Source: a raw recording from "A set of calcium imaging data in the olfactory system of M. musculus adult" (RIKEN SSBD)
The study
In vivo two-photon GCaMP imaging of sensory neuron cell bodies, their axon terminals in olfactory bulb glomeruli, and mitral/tufted cells, comparing activity during nasal airflow and during odors at several dilutions.

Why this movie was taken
It is one trial of a concentration series that includes octylamine, 'Pna' (probably phenethylamine) and blank trials. Odor here: octylamine 1:300 (inferred from the file label). A living, tracheotomized mouse; GCaMP3 (brighter when calcium rises) in mitral/tufted cells, inferred to be dendrites in glomeruli. Artificial sniffing, one cycle per 0.6 s (inferred). Both panels show the same 509 x 24 µm strip, 0.66 µm per pixel, enlarged 3x. Top: fluorescence, fixed contrast, gamma 0.8, lightly smoothed. Bottom: dF/F against the 48-53 s mean, 4 µm blur, detector offset not subtracted: black no change, red +30%, yellow +80%, white +150% or more, blue -25%, cyan -50%. 207 frames, 0.106 s apart, each the mean of 3 scans, covering 48.0 to 69.8 s of a 73 s recording. Odor onset was not recorded; about 55 s is inferred from other sampled trials' signal timing. Odor end is not given. No motion or bleaching correction.

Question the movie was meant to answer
Does fluorescence along the strip change around the odor period, and if so where, when and in which direction?

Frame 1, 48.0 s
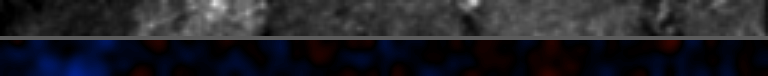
The strip crosses several glomeruli of the olfactory bulb, where sensory axons carrying a single receptor type release glutamate onto mitral and tufted cell dendrites. GCaMP3 in those dendrites brightens as calcium enters through voltage-gated channels and NMDA receptors, so it reports the bulb's output neurons after local processing. Periglomerular and short-axon cells can inhibit both the axon terminals and the dendrites, so an odor may raise calcium in one glomerulus and lower it in another. Artificial sniffing delivers regular airflow, which can itself drive sensory neurons mechanically; octylamine will test what odor adds to, or subtracts from, that ongoing drive.

At 48.0 s, about 7 s before the inferred odor onset, the dendrites are at baseline. The textured bright patch and its dimmer neighbors are probably separate glomerular tufts differing in GCaMP3 level, resting calcium or depth, and the dark gaps are probably vessels or borders between glomeruli. Most of the strip lies close to its own pre-odor mean, with weak, scattered deviations that fit noise. The dim tuft beside the brightest one sits modestly below its mean, perhaps a trough in sniff-coupled or spontaneous activity, though one frame of faint signal cannot separate that from noise.

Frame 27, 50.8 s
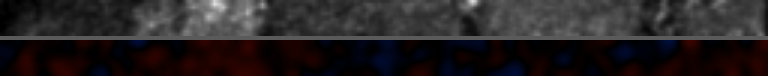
The mitral/tufted tuft in the brightest glomerulus is already active before odor, pulsing once per artificial sniff. Its calcium signal peaks at about 48.3, 49.0, 49.5, 50.1 and 50.8 s, swinging roughly 7% above and below its mean with a period near 0.6 s. The whole patch, about 85 µm wide, pulses together and stops sharply at its border with the dimmer neighbor, as expected if it is one glomerulus whose dendrites share axonal input and are electrically coupled. Air moving through the nose, with no odor added, probably drives its sensory axons at each inhalation, and calcium clears partly in between. The patch's texture shifts by far less than a micrometer, so sideways movement is a poor explanation, although a sniff-linked focus change remains possible.

The faint tissue beside it and the far end pulse in step but only by about 2-4%, and the middle tuft barely at all, so airflow drives glomeruli unequally. No lasting change has occurred; an odor response must exceed this rhythm in size or duration.

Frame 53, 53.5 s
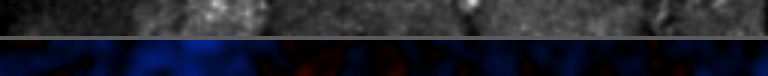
The mitral/tufted dendrites of the brightest glomerulus keep their sniff-paced rhythm before the inferred odor onset. Their calcium signal peaks about 5-8% above its mean at each cycle from 51.4 to 53.1 s, with troughs of about -8% between, and it is in one of these troughs at 53.5 s. That fall therefore repeats the ordinary cycle and is not odor-evoked inhibition. The patch again moves as a unit and stops at the border with the middle tuft, while the faint tissue on its other side follows at about half the relative size, through shared airflow drive or out-of-focus light.

The regular 0.6 s period, with no trend in its size, favors airflow-driven axonal input, with calcium clearing between sniffs, over slow spontaneous bursting. Small sniff-linked focus shifts remain possible. The wide tuft near the far end also pulses, by only about 2%, and peaks roughly 0.1 s after the brightest glomerulus. Such lags between glomeruli would be expected if their inputs or inhibition are timed differently within the sniff.

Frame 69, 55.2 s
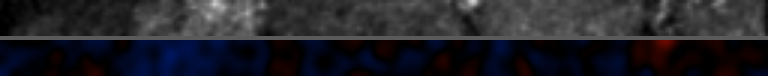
The mitral/tufted dendrites of the brightest glomerulus still cycle at the pace of the artificial sniffs, with no sign of odor. Their calcium signal is low at 53.5, 54.0, 54.7 and 55.2 s and modestly high between, at 53.7, 54.3 and 54.9 s. The cycle averages 0.6 s since 48 s and is well resolved, which strongly supports airflow-driven input. The faint neighboring tissue and the far end rise with it, weakly, while the adjoining middle tuft stays nearly flat. The low signal at 55.2 s is another trough, not odor inhibition.

The wide tuft has one slightly larger pulse, about +6% at 54.5 s, then settles again. At the far end, a thin bright process beside a dark gap reaches only about +5-7% between 54.9 and 55.2 s, little more than its pulse at 54.5 s. The tissue beyond the gap stays within about 2-3% of its mean, at +1% by 55.2 s. These are probably fluctuations of the resting rhythm or a slight shift of a bright process against a dark gap, so octylamine has not yet visibly driven any glomerulus.

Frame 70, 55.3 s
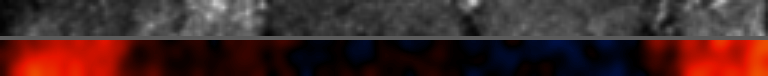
Octylamine has probably begun to drive the mitral/tufted dendrites of two separate glomeruli, at opposite ends of the strip. Between 55.2 and 55.3 s, calcium signal jumps by nearly 30 percentage points in both the faint tissue flanking the brightest glomerulus and the tissue beyond the far dark gap. Neither jumped more than a few percent in any earlier sniff. Such a rise within one 0.1 s step suggests a shared volley of sensory input arriving with one inhalation, with glutamate depolarizing the dendrites and opening calcium channels. The tissue texture stays in place and the tufts between barely change, which argues against brain movement.

The faint tissue now ends sharply at its brighter neighbor, so it is probably its own glomerulus rather than that neighbor's out-of-focus edge. The brightest glomerulus is only about 4% above its mean, within its usual cycling, and the wide tuft's 2% dip is too small to call inhibition.

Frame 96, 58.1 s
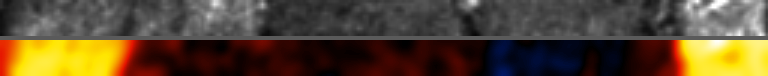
Octylamine now strongly drives two glomeruli, a third responds only briefly, and each sniff adds a pulse to the response. In both end glomeruli, mitral/tufted dendritic calcium climbs steeply from 55.3 s to twin peaks at about 56.0 and 56.7 s, averaging about +105% in the faint one and +140% in the far one, parts of which pass the display limit. Each then swings by about 25-40 percentage points per sniff, far more than before odor, and by 58.1 s they stand near +85% and +95%. Odor-laden sniffs probably renew axonal glutamate release before GCaMP3 has fully decayed, while receptor adaptation or presynaptic inhibition may trim the far peak.

The brightest glomerulus climbs more slowly, peaking near +36% at 56.0 s; its next sniff peaks shrink to +25, +16 and +12%. Weaker receptor drive, adaptation or periglomerular inhibition could end it. The middle tuft steps up by only about 5% and stays there.

A thin process within the otherwise unresponsive wide tuft rises to about +17% at 56.0 s and fades by 58.1 s; it may be a dendrite belonging to another glomerulus. The tissue around it stays within a few percent of baseline. Sharp borders and stable texture support glomerulus-specific input over movement.

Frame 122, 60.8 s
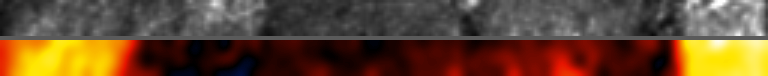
Octylamine drive persists but slowly weakens in the two end glomeruli, while the wide tuft beside the far one switches from slight suppression to weak activation. The end glomeruli's mitral/tufted dendrites pulse at every sniff: peaks fall from about +95 to +76% in the faint one and from +108 to about +90% in the far one, and troughs fall too. Adaptation of receptors or growing inhibition would fit a decline spread over many sniffs. The brightest glomerulus is back to cycling about its pre-odor mean.

The wide tuft's calcium sits about 3-4% below its mean from 57.8 to 59.0 s, and its own sniff pulse has almost vanished. Periglomerular or short-axon inhibition is plausible: in the trial with more dilute octylamine this tuft drops by about 12% and also loses its pulse. The blank trial's slow drift is larger than this dip, so the dip alone proves little.

The tuft regains baseline by 59.4 s and climbs from about 59.8 s, peaking at +12% at 60.1 s and +21% at 60.7 s, strongest in one patch while tissue texture stays in place. Waning inhibition or delayed excitation could cause this. Its pulses come near the end glomeruli's troughs, so it is not simply blur from their light.

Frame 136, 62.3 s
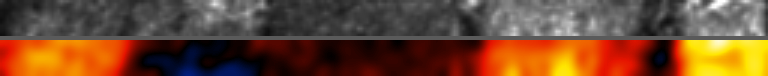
Octylamine now recruits the mitral/tufted dendrites of the wide tuft, whose climb began about 4.5 s after the two end glomeruli switched on. Each sniff lifts its calcium signal further, with peaks of about +30% at 61.2 s and +41% at 61.8 s, and +54% at 62.3 s across a sharply bounded zone about 70 µm wide. A narrower flank lags at about +30%. Texture stays in place and the rise continues sniff after sniff, so this is no brief burst.

The end glomeruli strengthen as well: the far one's sniff peaks recover from about +93 to +110% by 62.0 s and its troughs become shallower, while the faint one stops declining. The brightest glomerulus cycles with them, its troughs about 6% below baseline.

The wide tuft peaks during those troughs. Before odor it lagged the others by only about 0.1 s, so its timing has moved to almost half a cycle away. Mitral and tufted cells are known to lock to different sniff phases, with mitral cells attributed to feedforward inhibition (PMC6030445); a change in the balance of excitation and inhibition could shift the tuft's phase.

The delay may reflect slowly building glutamate input, which stronger odor recruits in weakly responsive glomeruli (PMC8059884), or fading inhibition.

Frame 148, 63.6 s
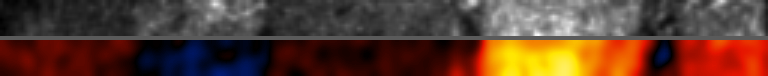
The two end glomeruli are losing their octylamine drive, while the wide tuft is still gaining it. After their 62.0 s peaks, both fall in the same sniff. Successive sniff peaks in the faint one drop from about +79 to +45 and +26%, and in the far one from +110 to +70 and +53%; at 63.6 s they stand near +10% and +28%. Peaks and troughs shrink together, so calcium is probably clearing while each sniff renews less of it.

The brightest glomerulus still cycles, with troughs about 6-9% below baseline, so airflow has probably not stopped. Odor ending is the likeliest cause, because glomeruli driven by phenethylamine in other trials also shut down at about 61-62 s; adaptation or inhibition could contribute.

The wide tuft's main zone reaches about +78% on average, near +90% in patches, and its flank nearly +50%. Its rise began about 2 s before the others declined, so it is not simply released by their silencing and is not purely an off response. Slower odor clearance or its own circuit could sustain it. It still peaks at the others' troughs, keeping its reversed sniff phase.

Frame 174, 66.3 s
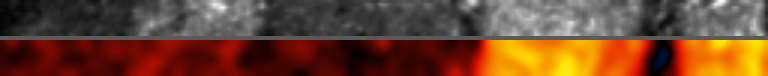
The two end glomeruli now part ways: octylamine-driven calcium in the far one stops falling and rebounds, while the faint one stays near baseline. The far mitral/tufted dendrites reach their lowest level around 64 s, then grow sniff by sniff, with peaks rising from about +44% at 63.9 s to +51% at 65.0 s and +61% at 66.3 s, and troughs from about +25 to +32%. Because peaks and troughs rise together, the sniff cycle does not explain the rebound. Lingering odor, renewed spiking or relief from inhibition could. The faint glomerulus keeps only small sniff pulses, up to about +11%. The brightest glomerulus edges upward too, its peaks growing from about +9 to +14%, slightly above its pre-odor range.

The wide tuft plateaus near +75-80% until 65.4 s and then begins to ease, still peaking at the others' troughs, so its entry and clearance of calcium are roughly balanced.

A small spot within the weakly active middle tuft brightens from about 64.1 s, holds until 65.7 s and fades by about 66.5 s, while its surroundings stay nearly flat. It is probably a burst in one dendrite or cell rather than glomerulus-wide input.

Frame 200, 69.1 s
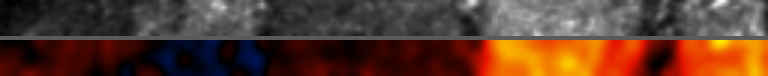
The far end glomerulus is regaining drive, while the wide tuft beside it loses some. The far one's mitral/tufted calcium pulses with every sniff on a rising base: peaks grow from about +61% at 66.3 s to +67% at 67.5 s and +75% at 68.1-68.6 s, and troughs from +37 to +46%. It stands near +48%, close to a trough, at 69.1 s. The brightest glomerulus pulses in step, between about -2 and +14%, so on average it sits slightly above its pre-odor level.

The wide tuft's peaks slip from about +73 to +59%, with only a small pulse on top, still opposite in phase to the others. Input that is fading slowly, or adaptation, would fit, as GCaMP3 alone should clear faster: half within about 0.2 s in cortical neurons (PMC3465963).

The faint end glomerulus stays within about 10% of baseline, so a single odor offset does not explain all three; different receptor sensitivities and local inhibition probably contribute. Activity clearly outlasts the first response, and no strong, sustained suppression has appeared.

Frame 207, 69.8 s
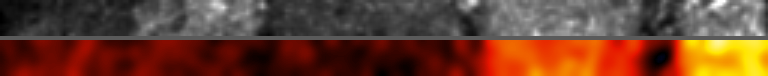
The mitral/tufted dendrites of the far end glomerulus are still driven once per sniff. Their calcium signal climbs from about +48% at 69.1 s to +76% at 69.3 s, falls to +46% by 69.6 s and is back at +75% at 69.8 s, one cycle in about half a second to 0.6 s. The brightest and faint glomeruli pulse weakly in step, between about 0 and +15%. The far signal loses some 30 points in 0.3 s, which calcium clearance can account for, since GCaMP3 fluorescence falls by half in about 0.2 s in cortical neurons (PMC3465963). Movement is therefore not needed to explain the swing, and the tissue texture stays in place.

The wide tuft eases from about +58% to +45%, with a brief rise at the others' trough, which fits its opposite phase and slow loss of input.

Overall, octylamine probably excites two end glomeruli early, one transiently and one with a rebound, and the wide tuft from about 4.5 s later. The brightest glomerulus responds only briefly. Sustained strong suppression is not evident, and this single trial cannot separate lingering odor from circuit activity.

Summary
Sensory axons excite mitral/tufted dendrites within each olfactory bulb glomerulus, while local interneurons shape that input. GCaMP3 probably reports the resulting dendritic calcium.

From 48 to 55 s, the brightest glomerulus pulsed about 7% above and below its mean every 0.6 s, the artificial sniff rate, so airflow probably drives it without odor; the blank trial shows the same rhythm. At 55.3 s, octylamine probably reached the two end glomeruli together. They peaked at 56.0-56.7 s, at about +105% in the faint one and +140% or more in the far one, then pulsed with every sniff. The brightest glomerulus joined briefly, reaching +36% at 56.0 s and settling back to its resting rhythm over the next few sniffs.

The wide tuft beside the far glomerulus dipped by 3-4% at 57.8-59.0 s, climbed from about 59.8 s and reached about +78% by 63.6 s. Both end glomeruli declined from 62.0 s. The faint one stayed near baseline, but the far one rebounded from about 64 s, its sniff peaks growing from +44 to about +75%. The wide tuft eased to about +45%.

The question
Fluorescence changes strongly around the inferred odor period, mainly upward and in separate glomeruli. The frames at 48.0 and 55.2 s show only weak deviations. By 60.8 s, both end glomeruli are strongly active and the wide tuft is just rising. By 63.6 s the wide tuft dominates, and at 69.8 s it and the far glomerulus remain active while the faint one is near baseline. Decreases are small: sniff-cycle troughs in the brightest glomerulus and the wide tuft's early dip, which is no larger than its drift without odor.

The movie clearly answers where, when and in which direction signal changed. The comparison trials support octylamine as the cause of the main changes: the blank lacks them, and a ninefold more dilute octylamine trial repeats the early end responses, the far rebound and a weaker, later rise of the wide tuft. In the two phenethylamine trials the far and wide glomeruli respond at once and have no such late rise. Odor timing is still unrecorded, though driven glomeruli falling at about 61-62 s across trials suggest when odor ended. The uncorrected offset makes percentages too low, especially in dim tissue, so the end glomeruli should not be ranked by them.

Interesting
1. The wide tuft starts to respond about 4.5 s after the end glomeruli, following a slight dip. Slowly building glutamate input, which stronger odor recruits in weakly responsive glomeruli (PMC8059884), or fading inhibition could explain this. In the dilute trial the tuft was about 12% below baseline during odor and rose only near its end, which favors inhibition but does not prove it. I am confident of the delay, less so of the inhibition. Repeat trials imaging axon terminals and mitral/tufted cells together, with and without GABA receptor blockers, would separate input from circuit effects.

2. The wide tuft changes its timing within the sniff. Before odor it peaks about 0.1 s after the brightest glomerulus; once active it peaks almost half a cycle away, uniformly up to its borders. Confidence in the shift is fairly high, because each sniff spans five to six frames, but its cause is open; a sniff-linked focus change could contribute. Recorded airflow, shifted sniff rates and a calcium-insensitive reference dye would test it.

3. The end glomeruli start together but part later: the far one rebounds while the faint one stays near baseline. Different receptor affinities with lingering odor, or persistent activity after odor, as described in mouse glomeruli (PMC13066794), could do this. I am confident of the divergence, not its cause. Measuring odor with a photoionization detector, varying concentration and stopping the airflow after odor would help.

